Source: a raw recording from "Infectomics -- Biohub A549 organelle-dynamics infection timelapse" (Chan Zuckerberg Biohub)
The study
Live A549 human lung adenocarcinoma cells carrying a fluorescent organelle reporter are filmed over time on Mantis, a label-free and light-sheet fluorescence microscope. With this marker there are uninfected, Zika virus (MOI 5) and dengue virus (MOI 5) wells, filmed to follow organelle dynamics during infection.

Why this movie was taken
It is one of 12 uninfected control fields (no virus or vehicle added), for comparison with the infected wells. Top panel: fluorescence, green = G3BP1, a cytosolic protein that gathers in stress granules. Magenta is assigned to a viral sensor, but these cells appear to lack it and only background is expected. Bottom panel: label-free phase of the same field, one plane. There are 22 frames, 27.8 min apart, from 5 h to 14.73 h after the other wells were infected; 0.190 µm per pixel. The record lists "2" as empty in the archive and shown black, probably a frame number. Fluorescence is a projection that may not span the whole cell depth, shown with gamma 0.7 and fixed contrast; the brightest parts can saturate. Bleaching, drift and focus are uncorrected. Fields of one well can overlap. The movie was not selected for any event.

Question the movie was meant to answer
Without virus, how is G3BP1 distributed in the cells, and do its distribution, its brightness or the cells themselves change over these hours?

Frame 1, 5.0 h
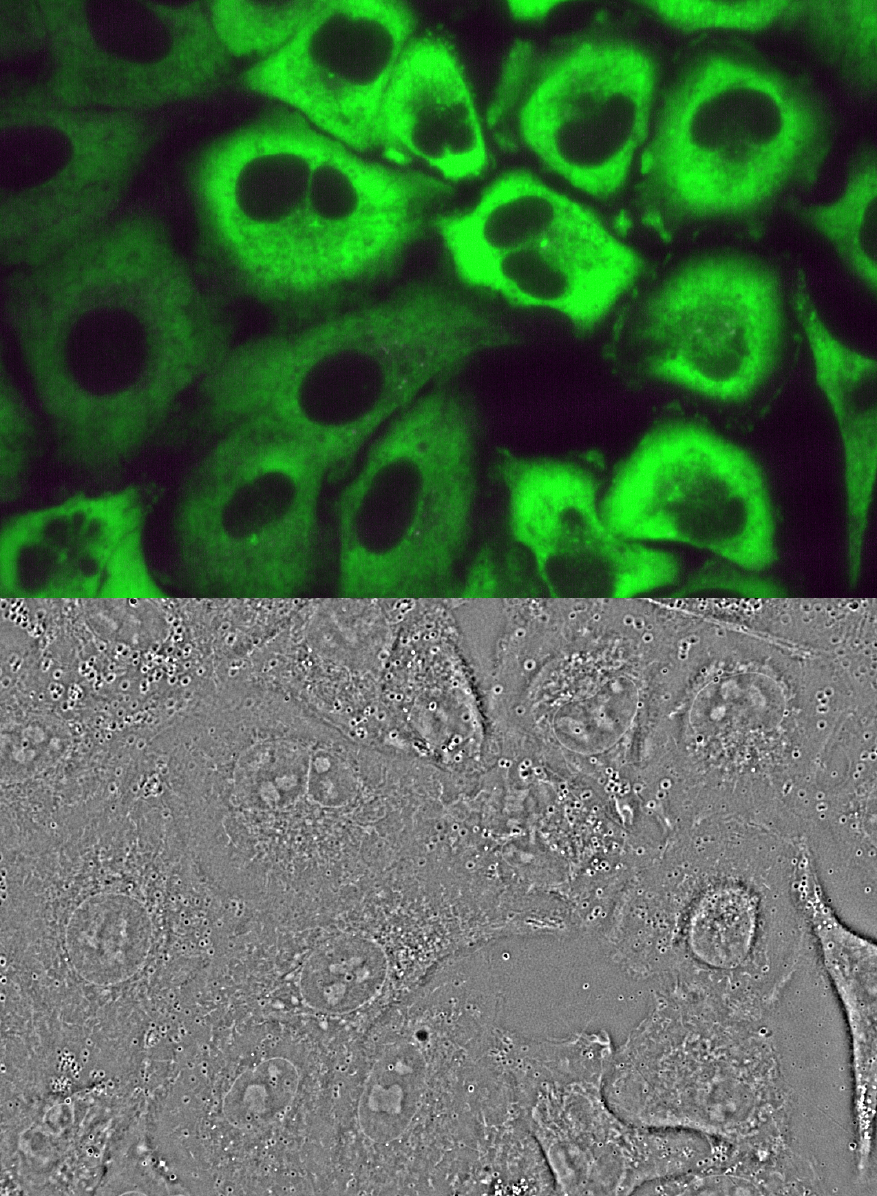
These A549 cells are unstressed: G3BP1 is spread through the cytosol and largely shut out of the nuclei, which stand out as dark ovals while phase shows their nucleoli. From other work, G3BP1 is an RNA-binding protein that switches conformation when translation stalls and ribosome-free mRNA builds up. It then links those mRNAs into stress granules, which disperse when translation recovers. Flaviviruses can interfere with this response, so these uninfected cells show how much G3BP1 clusters, fades or shifts without virus.

No cell contains the many large cytoplasmic granules of a full stress response. A compact spot beside the paired nuclei of one bright cell, and tiny specks in some others, could be small G3BP1 assemblies or autofluorescent vesicles, and one frame cannot separate these. Reporter level differs strongly between neighbours, probably from unequal expression, with cell thickness adding to it.

The cells form an incomplete sheet, with bare substrate between some of them. Several have two nuclei and one near the edge has a fragmented or multilobed nucleus, probably from earlier failed divisions, which are common in this cancer line. On the right, one cell has a compact, high-contrast nuclear region with poorly excluded G3BP1. It may be approaching mitosis or may simply be thicker there; later frames should tell.

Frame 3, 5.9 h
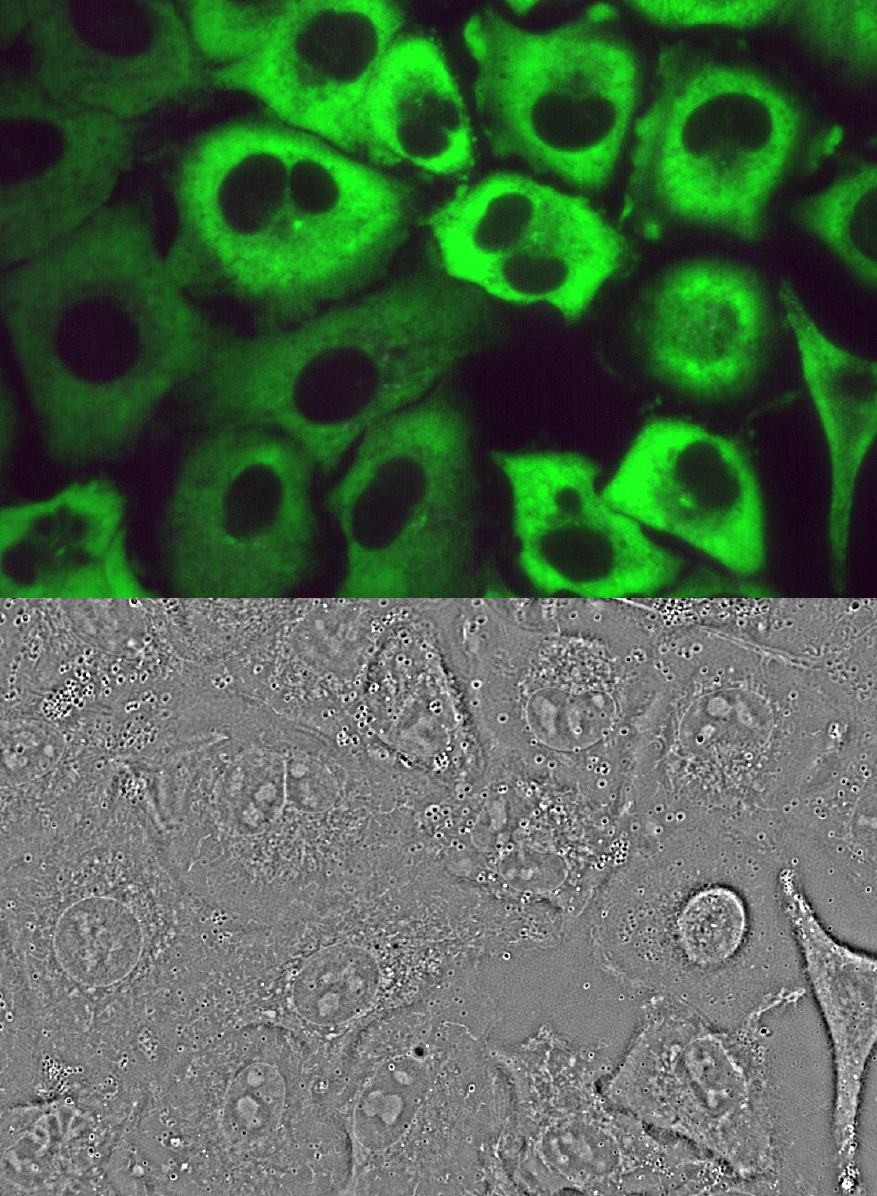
G3BP1 stays dispersed through the cytosol and out of most nuclei, so nearly an hour of imaging has not triggered a visible stress-granule response. Small bright spots now sit close to the nuclei in several cells, including the large cell with two nuclei and the cell below the rounded one. One compact spot beside the nuclei, rather than many granules scattered through the cytoplasm, argues against a stress response. The spots probably mark material gathered near the centrosome or Golgi, or autofluorescent lysosomes.

The suspected pre-mitotic cell has become rounder in the reporter, with its signal drawn around a compact, sharp-edged central region. Phase shows no aligned chromosomes or division, so mitotic entry remains possible but unproven; a thick, domed cell rising above its thin margin fits too. Between this cell and the one below, a thin G3BP1-containing strand that lay close along the domed cell at 5.0 h now stands farther out over the bare gap, thick and ruffled in phase. It is probably the ruffling front of a lamella, most likely the domed cell's, pushing into open space, although a process of the lower cell is possible. The lower cell has meanwhile changed shape and its nucleus has become more clearly defined, ordinary remodelling where the sheet is open.

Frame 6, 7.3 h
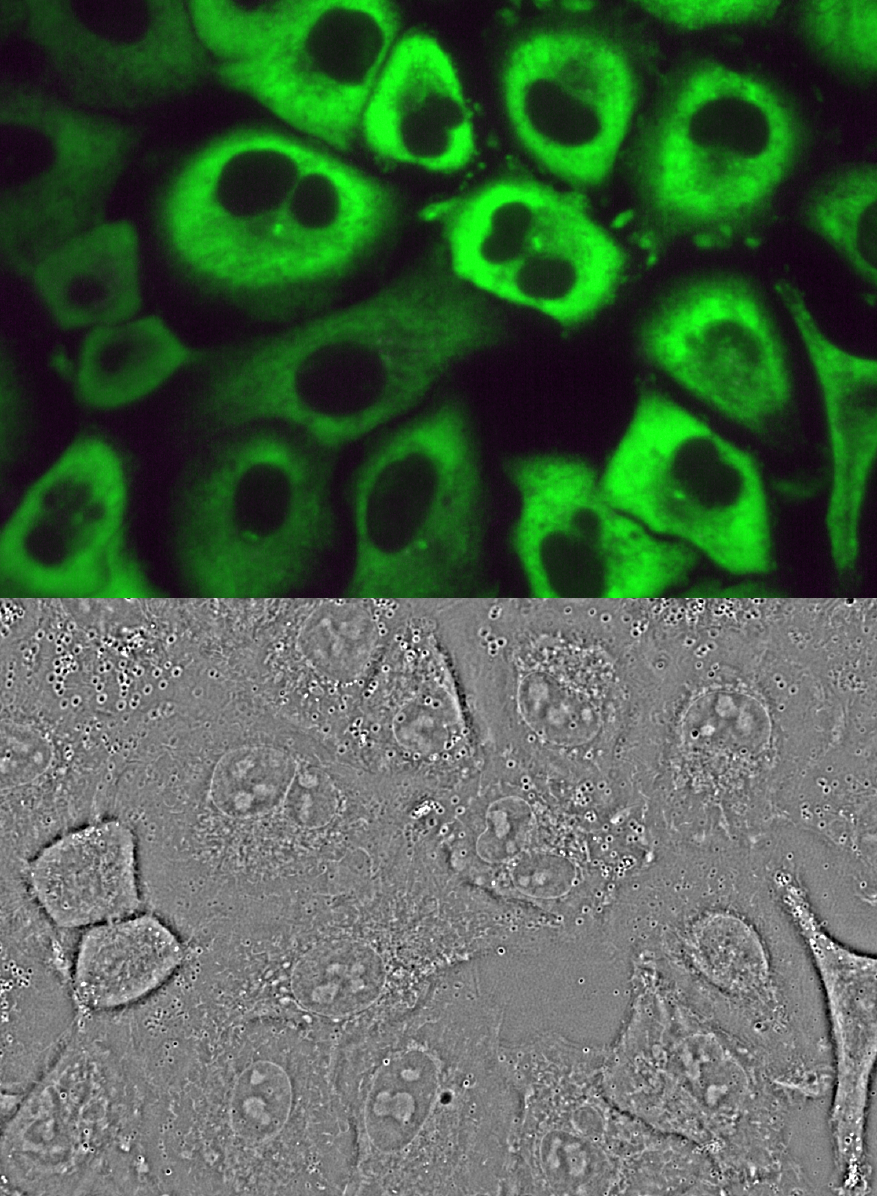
The dim, flat cell on the left has divided, showing that this control culture is still cycling under imaging. At 6.4 h its nucleus still excluded G3BP1, but the nucleoli had lost contrast in phase, consistent with prophase. By 6.9 h the cell had rounded up and G3BP1 filled it except for a narrow bar, the chromosome plate, because the nuclear envelope had broken down. Two daughters now lie on either side of that plate's position, still thick and touching. G3BP1 is again shut out of their small nuclei, so envelopes have probably re-formed. No granules appeared at any stage sampled.

The cell I suspected of entering mitosis did not divide; its compact centre broadened into an ordinary nuclear outline, favouring the domed-cell reading.

Single juxtanuclear spots persist, including one between the paired nuclei of the central bright cell, which fits a stable centrosomal or Golgi-associated body better than transient stress granules. Several margins have smoothed, leaving small G3BP1-containing pieces outside, probably retraction remnants.

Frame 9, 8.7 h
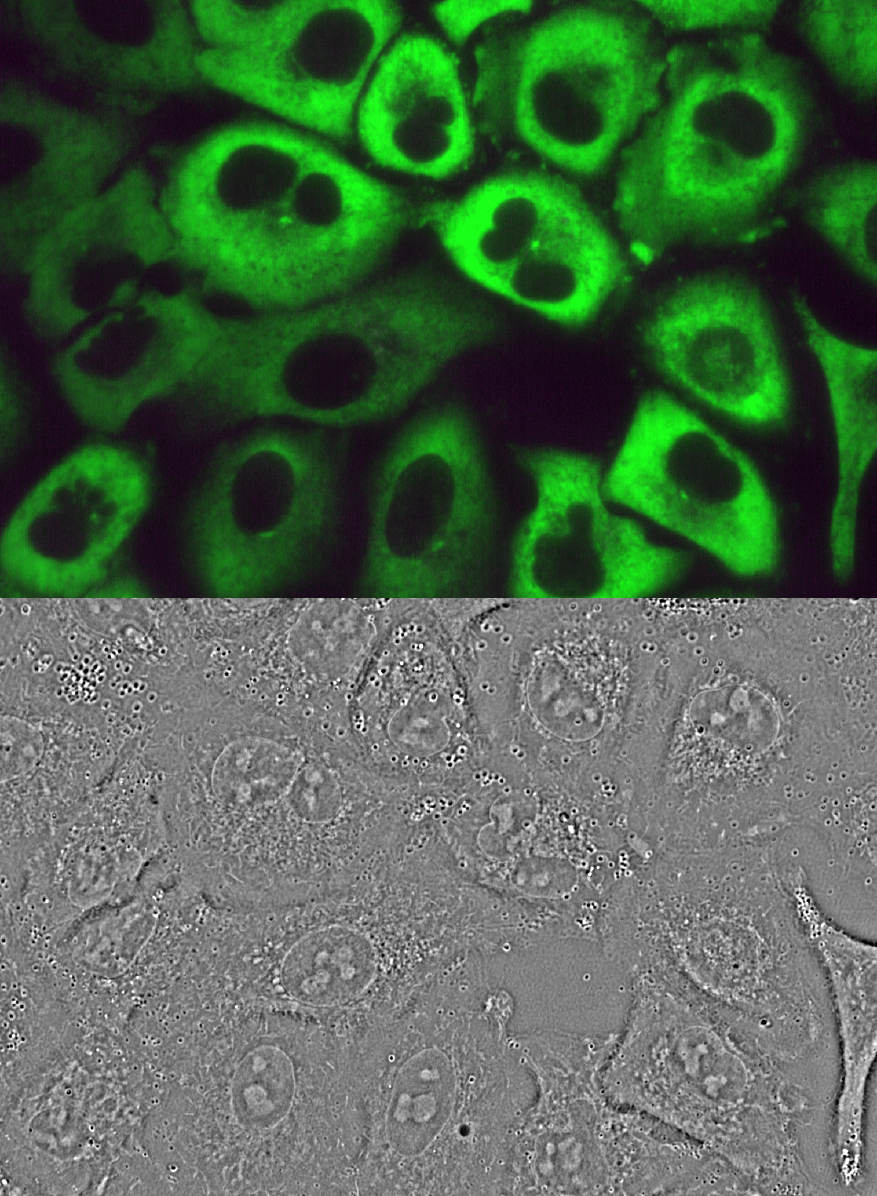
The two daughters are leaving mitosis and settling back into the sheet: they flattened most between 7.3 and 7.8 h, then kept spreading more slowly. Their thick phase edges have largely faded as adhesions and lamellae probably re-formed, and a narrow boundary still separates them. G3BP1 stays excluded from their enlarging nuclei, whose outlines now look irregular. Small dark compartments beside the upper nucleus could be vacuoles, gaps between overlapping margins or micronuclei; phase does not settle which.

The two large cells at the upper right have also gained broad, thin fringes carrying dim G3BP1, as cytoplasm spreads into their lamellae, so interphase cells are remodelling their edges too. A beaded strand beside the bare patch appeared at 7.8 h and was mostly gone half an hour later, fitting a short-lived protrusion or retraction fibre.

G3BP1 otherwise remains diffuse, with no stress-granule wave. The brightest cytoplasm is about a tenth dimmer than at 5.0 h, a mild loss that bleaching, focus or cell shape could each produce. The spot between the paired nuclei of the central cell persists throughout. The domed cell still has G3BP1 signal over its nucleus and has not divided, consistent with overlying cytoplasm or some nuclear reporter.

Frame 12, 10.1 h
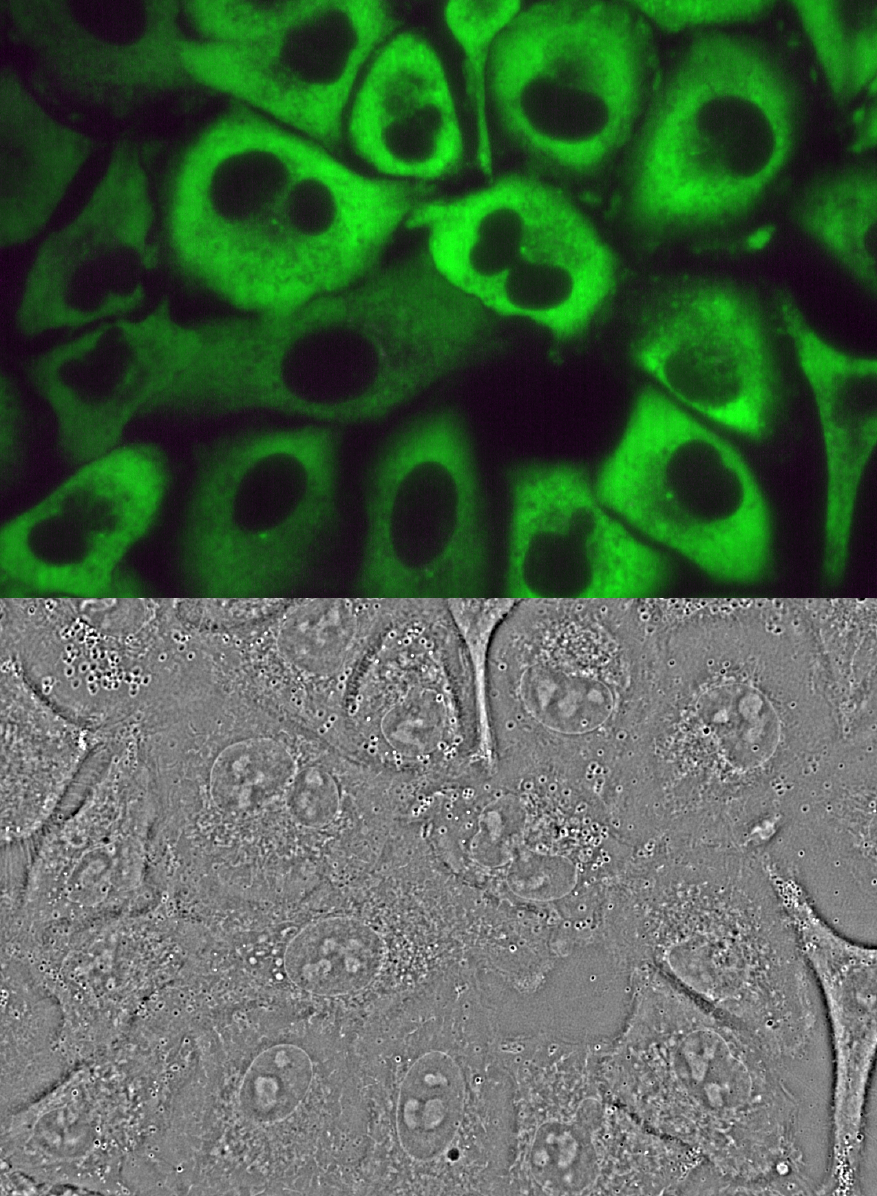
The sheet keeps remodelling without a stress-granule response. The two large cells at the upper right have drawn in much of the dim G3BP1 fringe they had extended, mostly by 9.2 h, leaving smoother reporter margins. Faint edges and ruffles persist beyond them in phase, so cytoplasm has probably drained from lamellae that are at least partly still attached. Several bright G3BP1-containing pieces that now look isolated coincide with ruffled ridges in phase, which favours folded lamellar edges over shed fragments. Above these cells, another cell drove a narrow process down between its neighbours.

The daughters are still spreading and have become more angular, with a wider gap between them. At the left edge, a flat cell has pulled back between 9.6 and 10.1 h, leaving parallel strands that look like retraction fibres. Its margin is now thick in phase, and dim G3BP1 fills the visible part with no excluded nucleus. It may be rounding for mitosis, although its nucleus could simply have moved out of view.

The domed cell's nucleus is clearer and lies nearer its lower neighbour, supporting overlying cytoplasm as the source of much of the earlier signal. Faint specks in its cytoplasm are too few and small to call stress granules.

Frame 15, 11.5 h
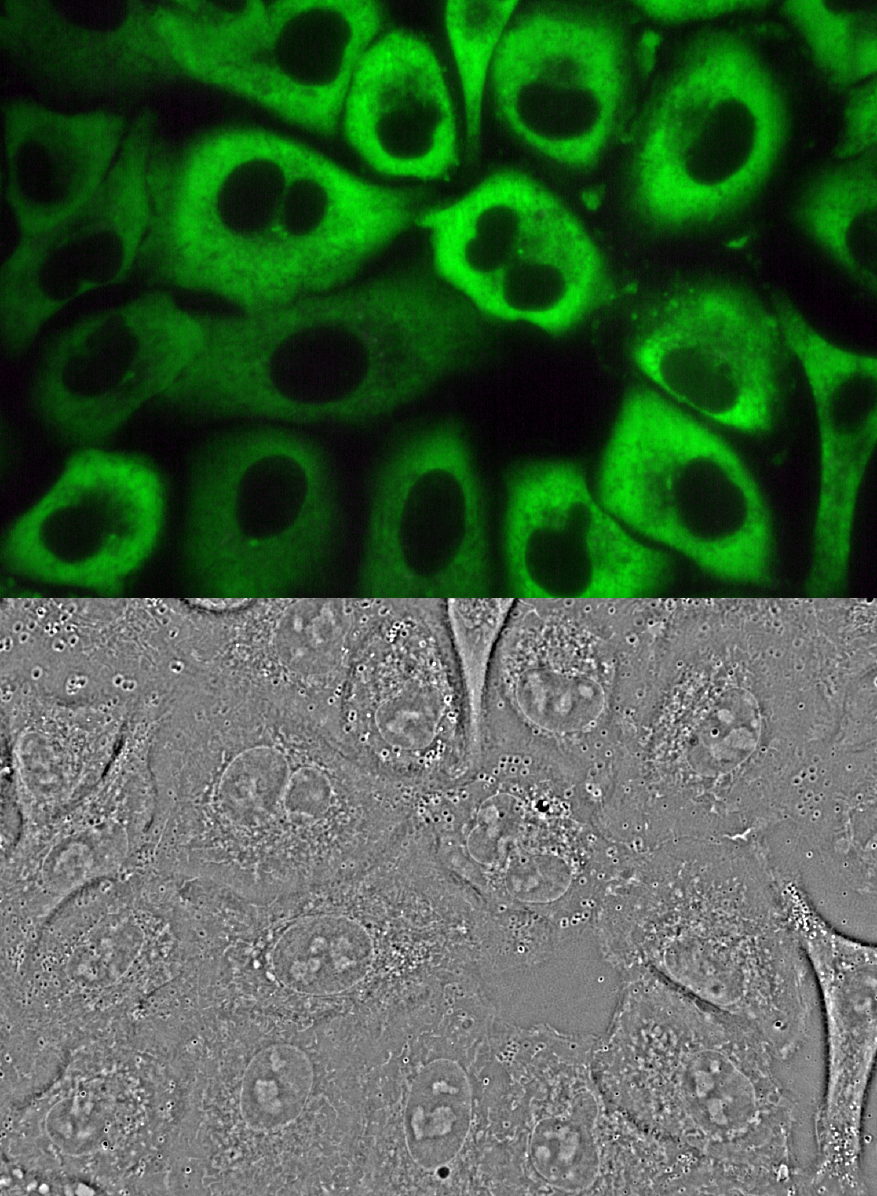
The flat cell at the left edge has probably divided. By 10.6 h the part in view was a smooth, thick-edged round body in phase, filled with G3BP1 and lacking a sharply excluded nucleus. By 11.0 h a small cell there had a nucleus that excluded G3BP1, and by 11.5 h it had flattened against its neighbour. A second thick-edged cell just enters the picture beside it, with a compact bright body at their shared border, so this is probably the sister and possibly the midbody. Retraction, rounding, entry of reporter into the nuclear space and respreading support the mitotic reading, although neither a chromosome plate nor cleavage was caught. The earlier daughters have smoothed their angular edges, the lower one most, but their nuclei remain irregular.

The narrow process at the top shortened by 10.6 h, then re-advanced as a broader wedge, as if cytoplasm followed the probing tip.

G3BP1 remains diffuse. The brightest cells have dimmed slowly, by about a quarter since 5.0 h, which cannot be assigned to reporter loss, bleaching or focus from this field. The domed cell's specks are now more distinct along its thin upper margin, but no neighbour shows such a group. They could be a few small G3BP1 assemblies, vesicles or membrane remnants; nothing here indicates a culture-wide stress response. The central cell's spot still sits between its nuclei.

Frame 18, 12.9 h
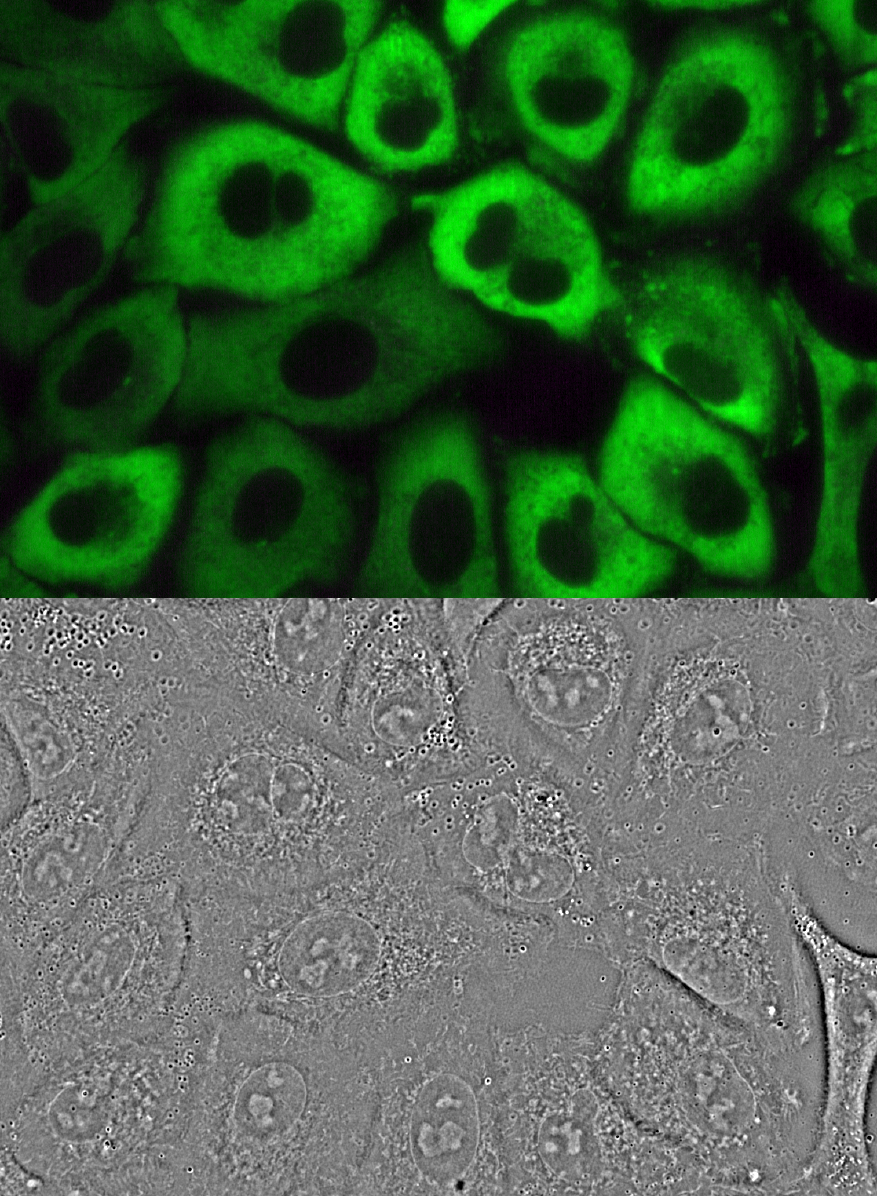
The sheet keeps trading contacts for open edges while G3BP1 stays soluble. The cell that pushed a wedge between its upper neighbours held it until about 12.4 h, then withdrew almost all of it by 12.9 h, leaving a compact bright edge. Such abrupt recoil suggests that the tip's adhesions gave way and cortical tension pulled the cytoplasm back. The large binucleate cell on the left drew in its tapered tail more gradually, while the central cell's corners extended short processes.

At the left, the recently divided cells are settling into interphase: thick phase borders have largely faded, and the previously irregular nuclei now look smoother and more oval, probably as chromatin decondenses and the cells flatten.

The domed cell's specks dimmed at 12.4 h, then reappeared near its upper-left margin. The central cell's spot, clear until 11.5 h, weakened at 11.9–12.4 h and cannot be picked out at 12.9 h; it may have dispersed or left the imaged depth. Dim cells looked weaker at 12.4 h and then recovered, which fits a passing change of focal plane. That dip lies on top of a slower decline: the brightest cytoplasm is still about a quarter dimmer than at 5.0 h, so mild bleaching or gradual reporter loss is not excluded.

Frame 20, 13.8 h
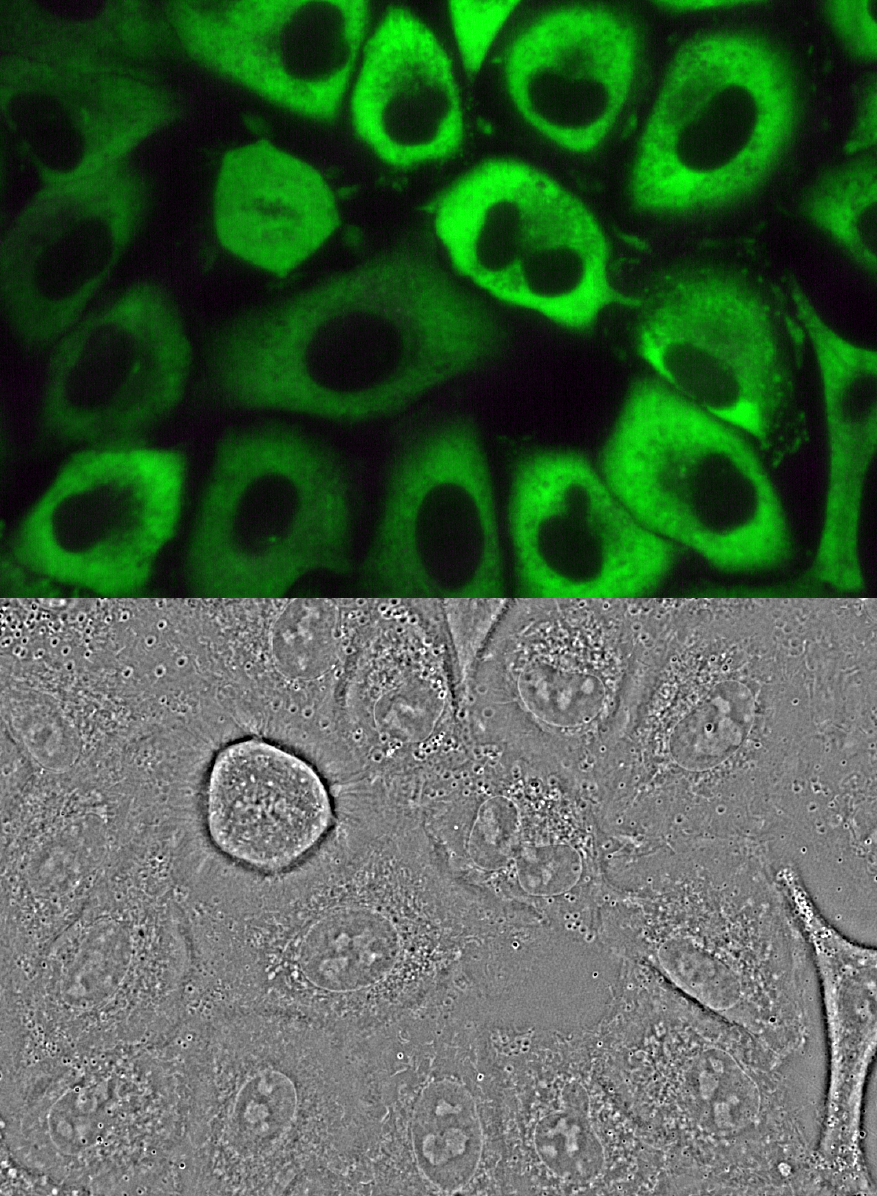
The large binucleate cell on the left has entered mitosis, with both nuclei breaking down together. By 13.3 h its outline had smoothed into an oval and G3BP1 was leaking into a blurred central area where two sharply excluded nuclei had been, so the envelopes had become permeable. By 13.8 h the cell was compact and thick-edged in phase, tethered by radiating retraction fibres, with small G3BP1-containing remnants outside. Only an irregular central band excludes reporter, probably chromosomes from both nuclei congressing towards a shared plate. Such a cell probably carries extra chromosomes and centrosomes, which can make division multipolar, but no spindle or anaphase is visible.

Its tail withdrawal by 12.9 h may therefore have begun mitotic rounding. Its dimmer G3BP1 probably reflects mixing into the nuclear space and changed cell height rather than loss, since neighbours stay similar. No granules formed in it.

The domed cell now carries more specks and fragments around its edge. Many lie over the thin lamella that phase shows beyond its bright cytoplasm, and so inside the cell. Small vesicles or minor G3BP1 assemblies therefore fit at least as well as shed remnants, while the ragged pieces at the outermost edge are probably ruffles or retraction remnants.

